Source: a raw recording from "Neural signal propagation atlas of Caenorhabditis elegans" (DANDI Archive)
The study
The authors stimulate single head neurons one at a time, usually about every 30 s, in immobilized but awake C. elegans while imaging calcium across the head. They ask how activity propagates from each neuron to the others and how this compares with the anatomical wiring.

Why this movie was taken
It is one excerpt of many recordings collected to build the atlas, not chosen for what it shows, and may be uneventful. The animal is an L4 of wild-type background (strain AML462), with nuclear GCaMP6s (brighter with more calcium) and the light-activated actuator GUR-3/PRDX-2 throughout its neurons. Left: fluorescence; small spots are neuronal nuclei, any much larger blobs probably not neurons. Right: dF/F against the first 7 s, orange up, blue down, saturating at ±60%, each frame averaged with the one before. A two-photon pulse is aimed at RMGL at 7.3-7.8 s; the ring marks the aim from 3 s before and is red during the pulse. Clip 0-58.49 s, 2 volumes/s; each frame is a maximum projection of about 25 planes, so depths overlap. No motion or bleaching correction: movement gives paired orange and blue edges, and a flash only during the pulse can be laser artefact. Scale not recorded; view may be rotated or mirrored.

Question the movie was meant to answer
Does calcium change in the targeted neuron or in other head neurons after the pulse, and if so where, when and in which direction?

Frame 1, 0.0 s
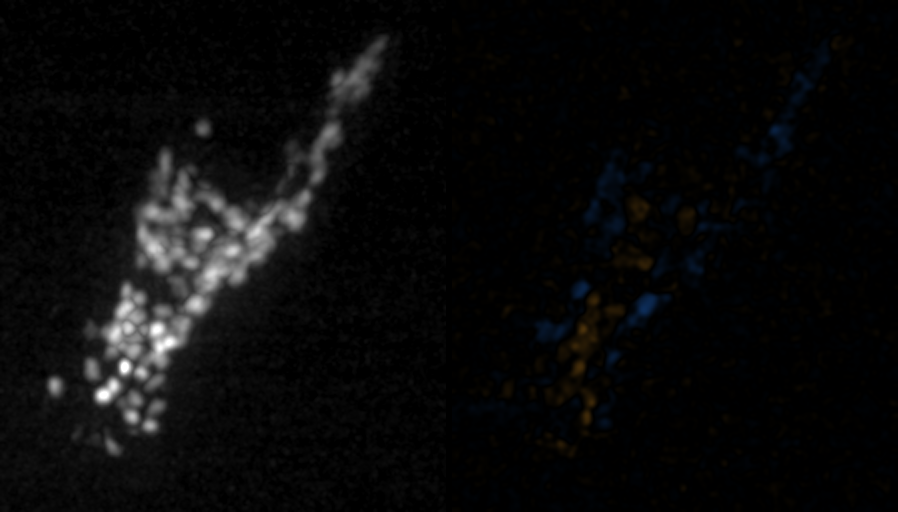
The neurons filmed here are those of the *C. elegans* head, whose cell bodies pack into ganglia around the pharynx and signal through the nerve ring by chemical synapses, gap junctions and extrasynaptic neuropeptides. Nuclear GCaMP6s marks each neuron as a separate spot and reports its calcium, which follows membrane activity with a lag. The separated round nuclei at one end are probably the anterior ganglion, a sparser gap the nerve ring, and the tapering chain at the other end the retrovesicular ganglion leading into the ventral cord.

The experiment will drive one neuron, RMGL, through GUR-3/PRDX-2, whose activation by light depolarises the cell. In other work RMG is a gap-junction hub linking several sensory neurons, including ASK and ASH, and it releases peptides. Its output is restrained by the NPR-1 receptor in wild-type animals. Activation could therefore spread to partners, or stay weak and local.

The network is now at unstimulated baseline. Most neurons sit close to their 7 s average, with faint positive patches in the anterior group and scattered negative ones alongside and behind it. These may be spontaneous calcium differences, but neighbouring patches of opposite sign also fit slight head movement, so no neuron can yet be called active.

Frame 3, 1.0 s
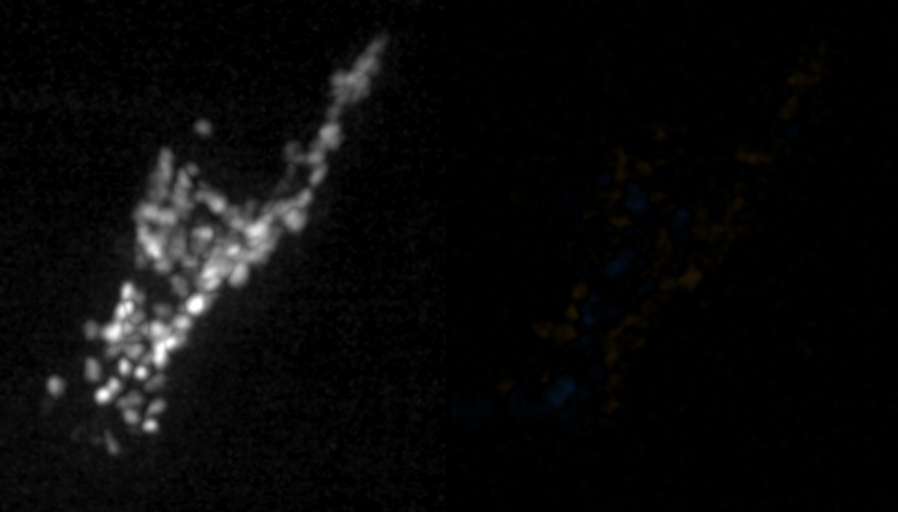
The head is probably still settling mechanically, and no neuron shows a convincing calcium transient. The departures from baseline seen at 0 s fade by half a second. By 1 s several have weakly reversed: some anterior nuclei lose their positive signal, while nuclei along the ventral side and the chain toward the nerve cord move from slightly below average to slightly above.

A flip this fast, spread across separate ganglia, is hard to explain by calcium alone. Nuclear GCaMP6s usually takes seconds to fall, and neurons this far apart rarely switch together. A slight roll or shift of the head fits better, perhaps from residual muscle activity in this awake animal, and the nuclei do change their overlap and spacing a little. This strengthens the earlier suspicion of movement.

One nucleus bordering the nerve-ring gap brightens and stays bright, but only returns to about its own average, so spontaneous activity there remains possible but unproven.

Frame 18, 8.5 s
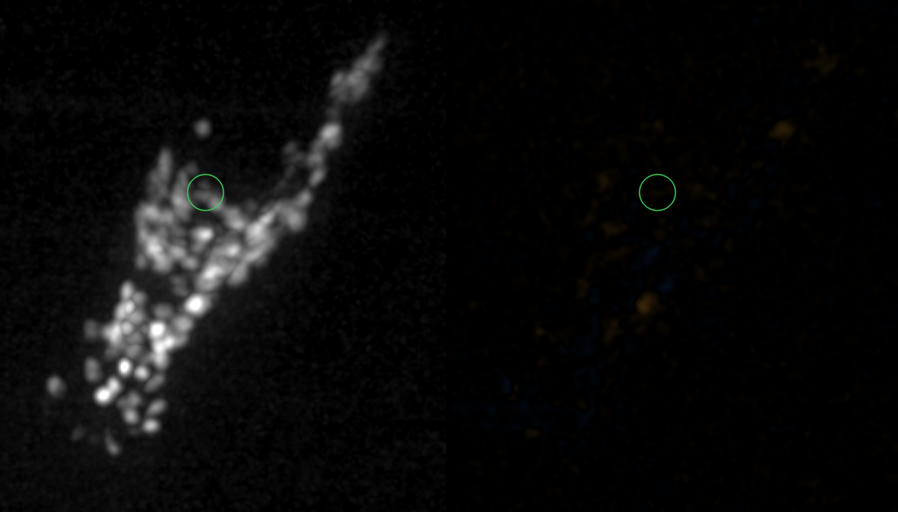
RMGL has not visibly responded 0.7 s after its pulse. The aim point brightens faintly at 7.5-8.0 s, while the background glows slightly too, then is back at baseline by 8.5 s, so that flicker is probably laser light rather than calcium. The silence doesn't rule out depolarisation, since GUR-3/PRDX-2 signalling and nuclear GCaMP6s both add delay.

Two other neurons now stand out as compact, nucleus-sized rises without a paired negative edge. One, in the chain toward the ventral cord, was already positive before pulse onset, so it is probably spontaneously active. The other, a bright nucleus on the ventral side bordering the nerve-ring gap, rises between 7.0 and 8.5 s. Its timing allows a route from RMGL, but it had lifted weakly at 6.0-6.5 s as well, so coincidence or head posture is at least as likely.

Before the pulse, anterior and ganglion nuclei went weakly positive together at 5 s and negative at 6 s, which again fits head movement. The streak outside the tissue appears in the fluorescence at 6.5 s, before the pulse, and is not neuronal.

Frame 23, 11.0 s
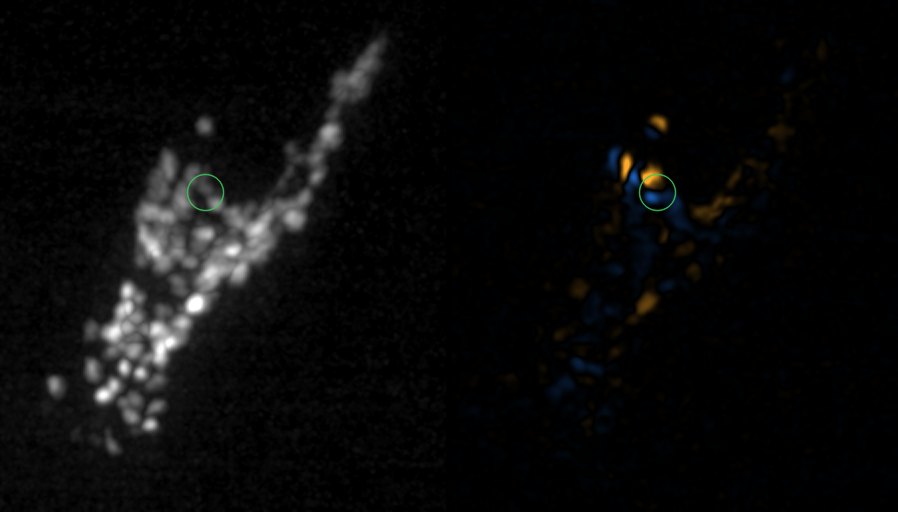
The tissue around RMGL shifts from 9.0 s, about 1.2 s after the pulse ends, so movement now dominates the signal there. RMGL's surroundings show adjoining rises and falls rather than a filled nucleus. These ease slightly at 10.0 s, then by 10.5-11.0 s extend to the neighbouring elongated nucleus and tug at the isolated nucleus beyond the ganglion. The targeted nucleus does not brighten, so a calcium rise in RMGL is unproven, though displacement could hide a modest one.

The nuclei shift in different directions while most anterior ones barely move. That suggests local deformation, probably a pharyngeal or body-wall muscle contraction, rather than whole-head drift. The stimulus may have evoked it, but one trial cannot separate that from spontaneous movement.

The isolated nucleus is already about a fifth brighter from 9.0 s, before its paired edges appear, so calcium may be rising there. A small, dim neuron beside RMGL's ganglion, toward the ventral chain, is up by about a quarter to a third at 10.0-10.5 s, but it lies in the deforming tissue. The ventral neuron bordering the nerve-ring gap stays elevated with a dip at 10.0 s, and the nerve-cord chain neuron fluctuates, so both remain of uncertain cause.

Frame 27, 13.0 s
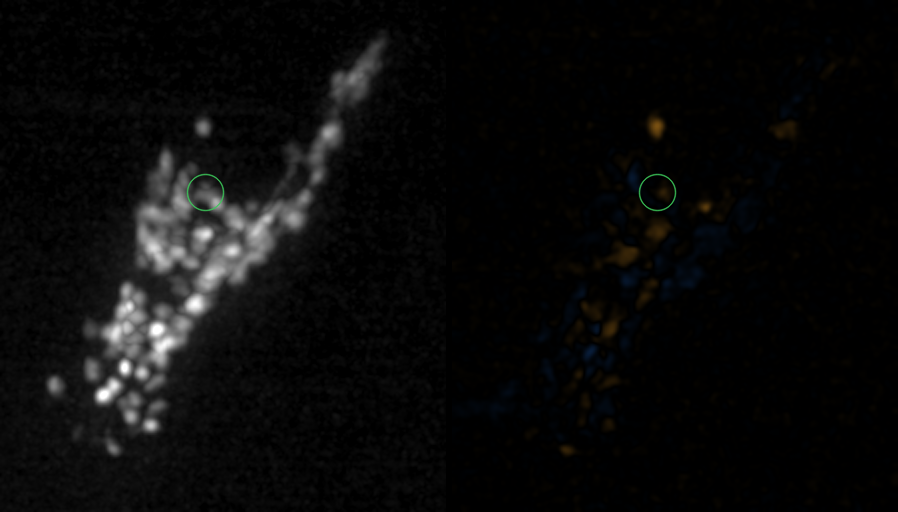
The tissue around RMGL springs back, so the contraction suspected earlier was brief: the adjoining rises and falls halve by 11.5 s and nearly vanish by 12.0 s. Because each frame is averaged with the one before, the recoil itself probably took about half a second, fitting muscle relaxation better than calcium decay. With the tissue back in place, RMGL shows at most a faint, partial rise at 12.5-13.0 s, so there is still no clear response about 5 s after the pulse.

Two other neurons do look activated. The small neuron beside RMGL's ganglion, toward the ventral chain, emerges as a compact nucleus from 11.5-12.0 s, about half above baseline. It stays up after the recoil, so displacement alone explains it poorly. The isolated nucleus loses its paired edges and becomes a filled rise of roughly 35-70%. Both begin within a few seconds of the pulse, so an input from RMGL is possible, but spontaneous activity would look the same in one trial.

The chain neuron toward the nerve cord peaks at 11.5 s and eases, while the ventral neuron bordering the nerve-ring gap fades by 13.0 s. The mixed-sign patches then appearing across the anterior and ganglion nuclei probably reflect another slight movement.

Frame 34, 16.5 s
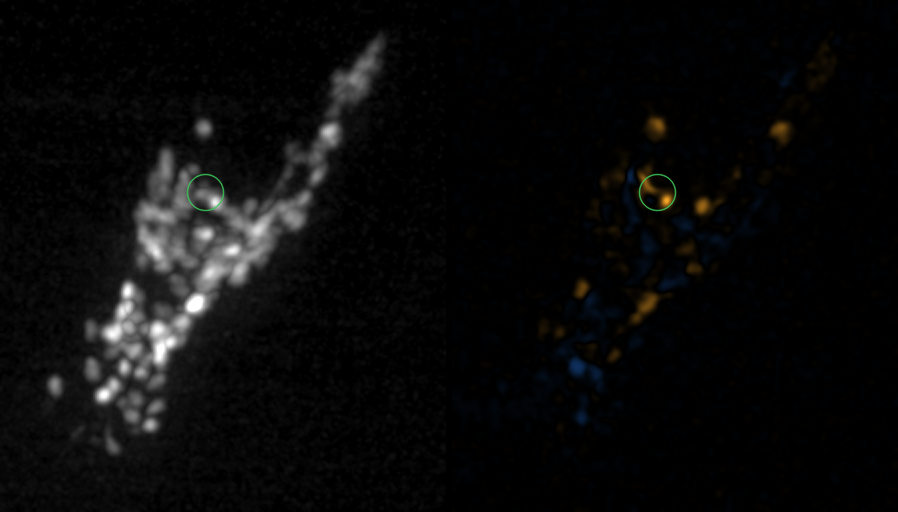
A slow calcium rise is probably developing in a neuron at the edge of the aim point. A weak band there at 13.5 s strengthens and, by 16.0-16.5 s, concentrates into a compact nucleus more than half above its baseline. This steady climb over about 3 s looks more like calcium accumulating than like the earlier recoil. It is a good candidate for an RMGL response, but it starts nearly 6 s after the pulse, sits off-centre and adjoins a fainter nucleus nearer the aim centre that is not yet clearly raised. A delay alone doesn't exclude it, because GUR-3/PRDX-2 responses can build slowly: in another animal of this dataset, targeted M2R rose only about 4 s after its pulse.

The isolated nucleus, the chain neuron and the small neuron beside RMGL's ganglion were all up before this climb, so they cannot simply be following it. They could share input with RMGL or be spontaneously active.

One anterior nucleus dims from about 14.5-15.0 s and stays low, suggesting a calcium fall or a small tilt. Paired edges on the elongated nucleus at 15.0 s fade within a second, so that was another brief local movement like the one at 9-11 s.

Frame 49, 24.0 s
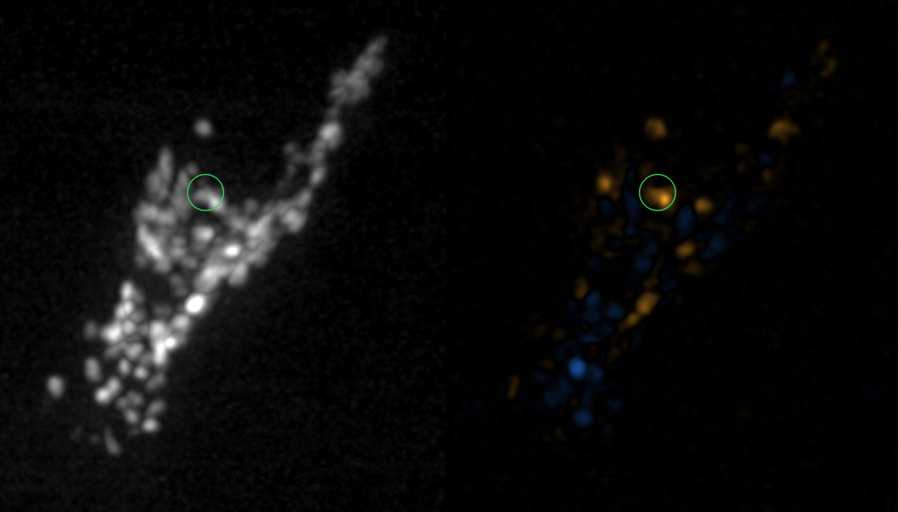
The neuron at the edge of the aim point keeps its calcium high instead of firing briefly. It peaks about 65% above baseline around 18-19 s, stays near that through 22 s and has begun to ease by 24.0 s. A second nucleus, next to it and nearer the aim centre, fills in from about 18 s and is clearly raised by 22.5-24.0 s, so two neighbouring neurons now contribute at the aim point. Either could be RMGL, whose calcium stays raised during sustained input in other work (PMC4440410). Neither is tied to the pulse by one trial.

A neuron on the other side of RMGL's ganglion climbs gradually from about 17-18 s and is clearest at 22.5-24.0 s, about half above baseline. The small neuron toward the ventral chain holds steady at roughly 60-65%, and the isolated nucleus peaks near 17-20 s before easing. These neurons rise in succession rather than together, so they could belong to one spreading response or be independently active.

The anterior nucleus that dimmed earlier recovers only partly at 19.0 s, then falls deeper by 24.0 s. Its anterior neighbours darken with it, so calcium decrease and slight tilt both remain possible.

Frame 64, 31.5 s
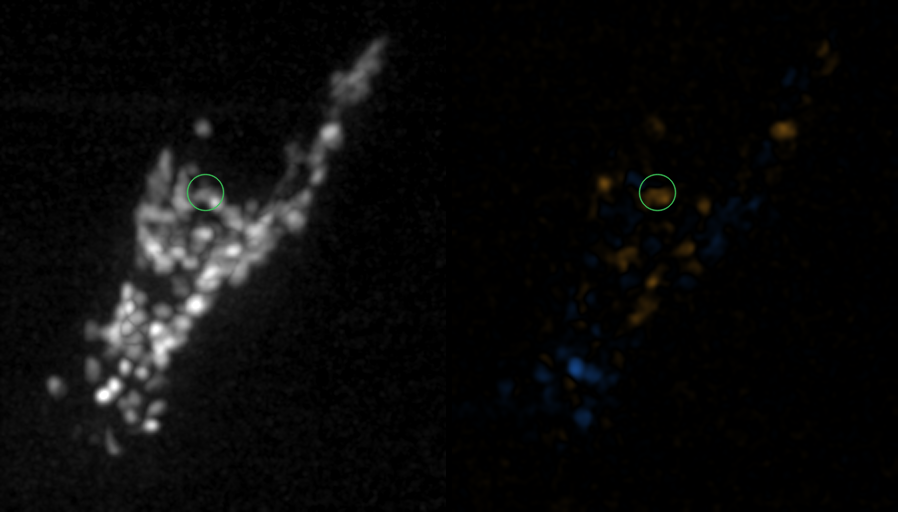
The neuron at the edge of the aim point is clearing its calcium. It falls through this interval, crossing half its peak near 27 s and reaching about a fifth above baseline by 31.5 s. A rise over several seconds, a plateau of only a few and a slow, smooth fall fit a real nuclear GCaMP6s transient better than displacement.

Its neighbour nearer the aim centre does not follow. It stays about half above baseline as two distinct lobes become visible around 27-29 s, and by 30.0-31.0 s it is the brighter of the two relative to baseline. The remaining signal therefore shifts toward the aim centre because a different neuron is active, making that neuron a candidate RMGL as well.

The neuron across the ganglion starts to ease but remains raised. The small neuron toward the ventral chain stays up at about 40-50%. The isolated nucleus swings between weak and moderate elevation, so movement mixes with any decay. These different time courses argue against one shared drive.

The anterior nucleus almost returns to baseline at 25.0 s and is low again by 26.5 s, while patches across the ganglia change with it. Recurrent small head movements probably cause these swings, though its average keeps drifting down.

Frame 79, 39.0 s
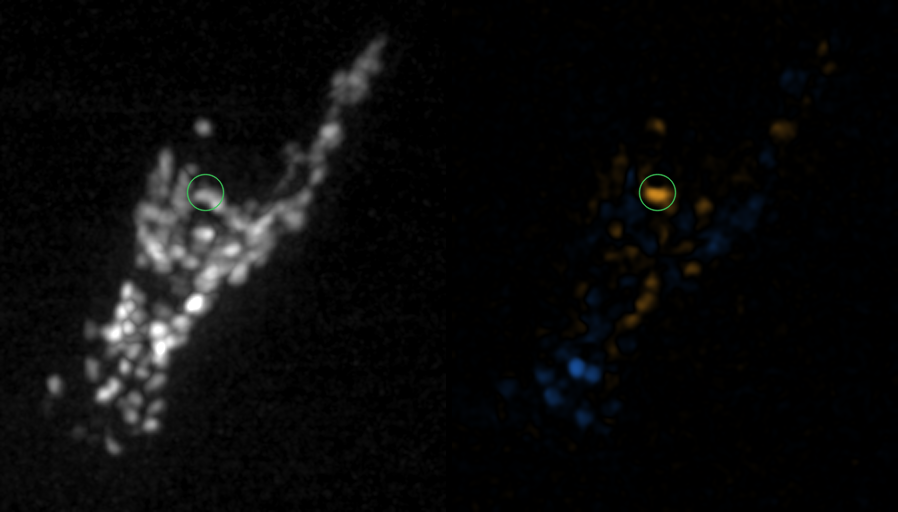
The two neurons at the aim point have now parted. The one at the edge is only about 15% above baseline, so its transient is nearly over. Its neighbour nearer the aim centre carries the remaining signal at about 55-60% on average, swinging up at 33.0 s, down by 34.0-36.5 s and reaching its brightest of this interval at 39.0 s. Its position makes it the better match to the laser's aim, but the swings are too irregular to read as separate calcium events, and it rose too gradually to be tied to the pulse.

The ganglia alternate between two patterns: raised ventral nuclei at 34.0, 35.0 and 39.0 s, and a raised mid-ganglion cluster at 36.5-38.0 s. The head is probably shifting between two slightly different postures, as it has in smaller glimpses since before the pulse. The isolated nucleus weakens during the second pattern and returns afterward, so part of its signal depends on position.

The anterior nucleus and its neighbour stay low through both patterns, making a real calcium decrease more plausible, though lasting tilt remains possible. The neuron across RMGL's ganglion is fading, whereas the small neuron toward the ventral chain stays about half above baseline. The chain neuron stays modestly raised.

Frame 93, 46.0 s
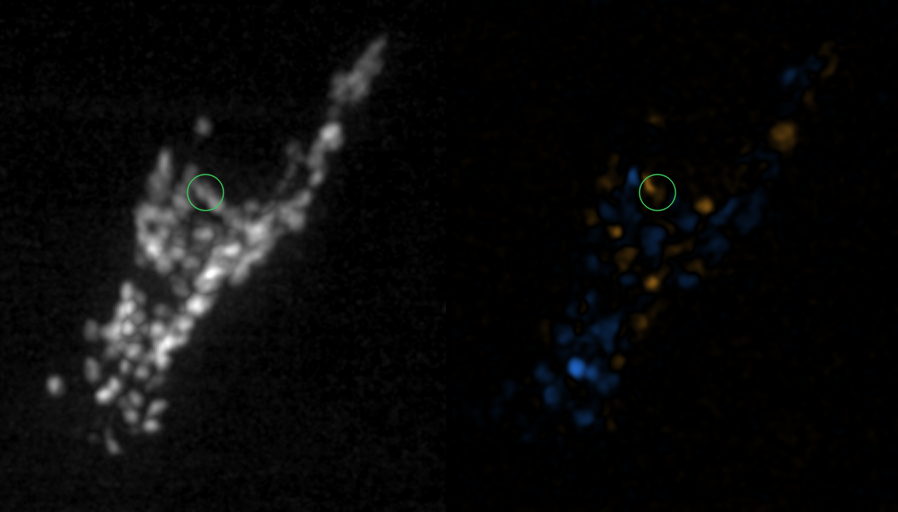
The nucleus near the aim centre keeps a sustained elevation interrupted by brief displacements. It is strongest at 39.5-42 s, about 70% above baseline, almost vanishes at 43.5 s, is back by 45.0 s and has collapsed to a thin slanted band at 46.0 s. Nuclear GCaMP6s should not clear and refill that fast, and its neighbour at the edge, now back at baseline, dips below it in the same frames. Local movement like that at 9-11 s therefore explains the dips, but not the smooth rise and fall of the edge neuron earlier.

The ganglia swing too: the row of ventral nuclei lights up at 40.0, 41.5 and 45.0 s and fades in the dips, while the mid-ganglion cluster peaks at 40.0 and 43.5 s. Recurrent muscle activity probably drives this.

Steadier signals survive these shifts. The low anterior nucleus and its neighbour stay down by about 35-45%, and the small neuron beside RMGL's ganglion, toward the ventral chain, stays about 60% up, making real calcium changes plausible in both. The neuron on the far side of the ganglion has nearly returned to baseline. The chain neuron brightens again by 46.0 s. None is tied to the pulse.

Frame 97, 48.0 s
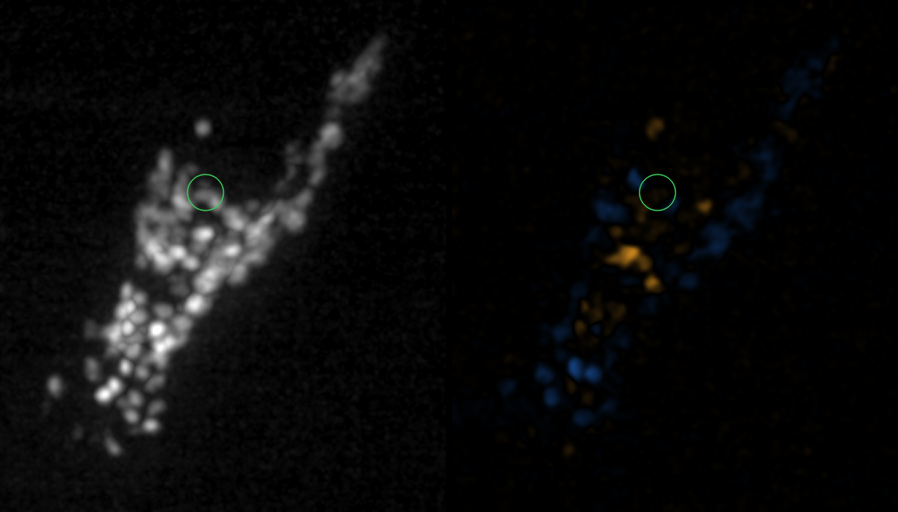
The head probably flips again between its two postures, and this movement, more than calcium, sets what most neurons show. The nucleus at the aim point goes from a slanted band at 46.5 s to a filled elevation at 47.0-47.5 s, then returns to about baseline at 48.0 s, again too fast for nuclear GCaMP6s to clear. At that last step the mid-ganglion cluster brightens, while nuclei along the ventral side and toward the nerve cord dim together, as local muscle contraction could produce.

The chain neuron loses most of its elevation within the same half second, so its brightening at 46.0 s was at least partly positional.

The isolated nucleus moves the other way, from near baseline at 46.5 s to modestly raised at 48.0 s, so part of its signal also follows posture. The small neuron beside RMGL's ganglion stays clearly up through the flip, easing a little at 48.0 s, and remains the steadiest rise. The low anterior nucleus remains down but less deeply at 48.0 s, so tilt probably contributes.

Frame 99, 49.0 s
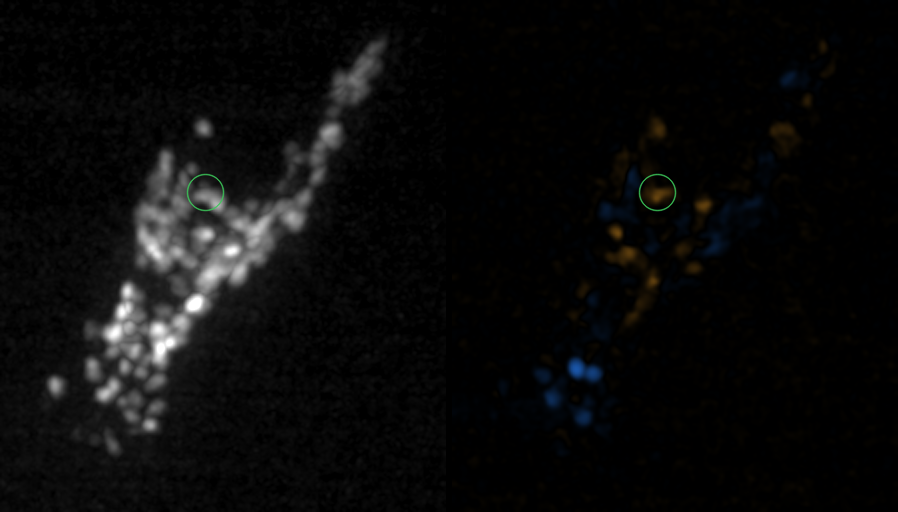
The head is probably swinging back from the posture it took at 48.0 s. It pauses through 48.5 s, then the nuclei change their overlap across the anterior group and ganglia by 49.0 s, as expected from another brief muscle contraction or relaxation. In that half second, the nucleus at the aim point regains a modest elevation, the mid-ganglion cluster eases, ventral nuclei lose much of their deficit and the chain neuron becomes positive again. Such widely separated reversals support a positional cause, so this return is not a new RMGL response.

The isolated nucleus and the small neuron beside RMGL's ganglion, toward the ventral chain, stay raised through the swing, which keeps real calcium plausible in both. The low anterior nucleus and its neighbour deepen while several surrounding nuclei return toward baseline. Their persistent deficit may be a calcium decrease, but the abrupt deepening is probably tilt. The ventral neuron bordering the nerve-ring gap also brightens, too suddenly to separate calcium from movement.

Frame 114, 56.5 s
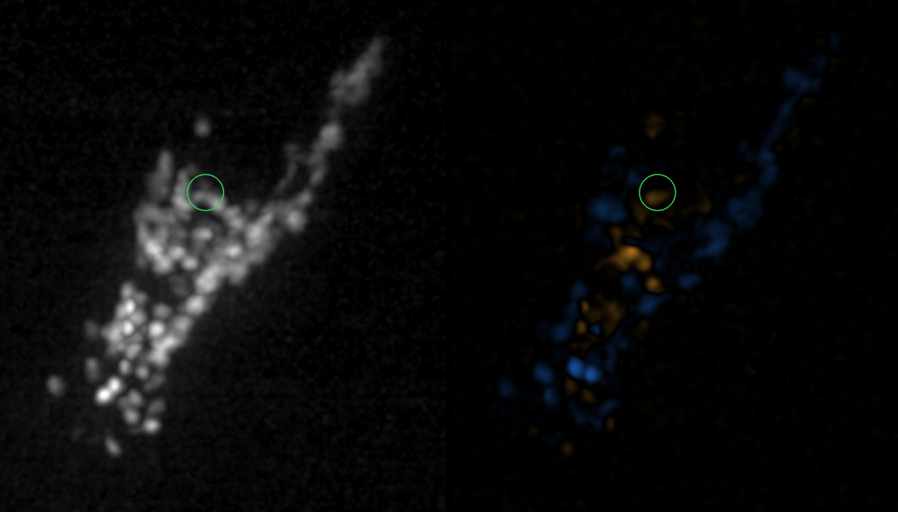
The head keeps alternating between its two postures, probably through brief muscle contractions, and by 56.5 s this movement masks most calcium changes. Ventral nuclei are raised at 51.5 s, the mid-ganglion cluster dominates at 53.0-54.0 s, the first pattern partly returns at 55.0 s, and the second is back more strongly at 56.5 s. Nuclei along the ventral side and the chain toward the nerve cord then dim together within 1.5 s. That is too abrupt for bleaching and too widespread to read as inhibition.

The nucleus near the aim centre brightens at 51.5-52.5 s, weakens by 55.0 s and is a modest band at 56.5 s. On average it is still raised, so its calcium has probably not fully cleared, but no new RMGL response can be separated from movement. The small neuron beside RMGL's ganglion stays up through 55.5 s, then drops almost to baseline at 56.5 s as the posture changes, so that drop is probably positional.

The isolated nucleus remains raised, though weaker, and the low anterior pair stays down through every swing. These are still candidates for slow calcium changes, none linked to the pulse.

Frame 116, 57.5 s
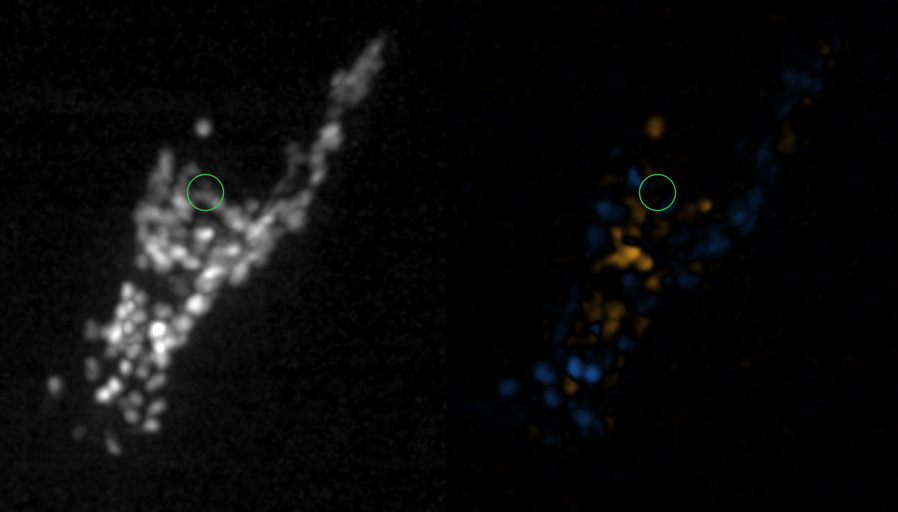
The head is probably moving further into its second posture, and the nucleus at the aim point loses its remaining elevation as it does. Its modest band weakens at 57.0 s and is about baseline by 57.5 s, with a slight deficit at the edge. Over the same second, the mid-ganglion cluster stays raised and broadens, and a nucleus on the anterior side of the nerve-ring gap brightens sharply. Calcium entry could explain that brightening, but surrounding nuclei change their overlap at the same time, so position is the likelier cause. The ventral and nerve-cord deficits partly lift, again too fast for release from inhibition.

The small neuron beside RMGL's ganglion regains most of its elevation by 57.5 s, so its loss at 56.5 s was a brief displacement and not the end of its rise. The isolated nucleus also dips at 57.0 s and is clearly brighter at 57.5 s, so its level depends partly on posture. The low anterior pair stays down and remains a steady candidate for a slow calcium decrease, though lasting tilt is possible. Nearly 50 s after the pulse, no RMGL response or spread from it is established.

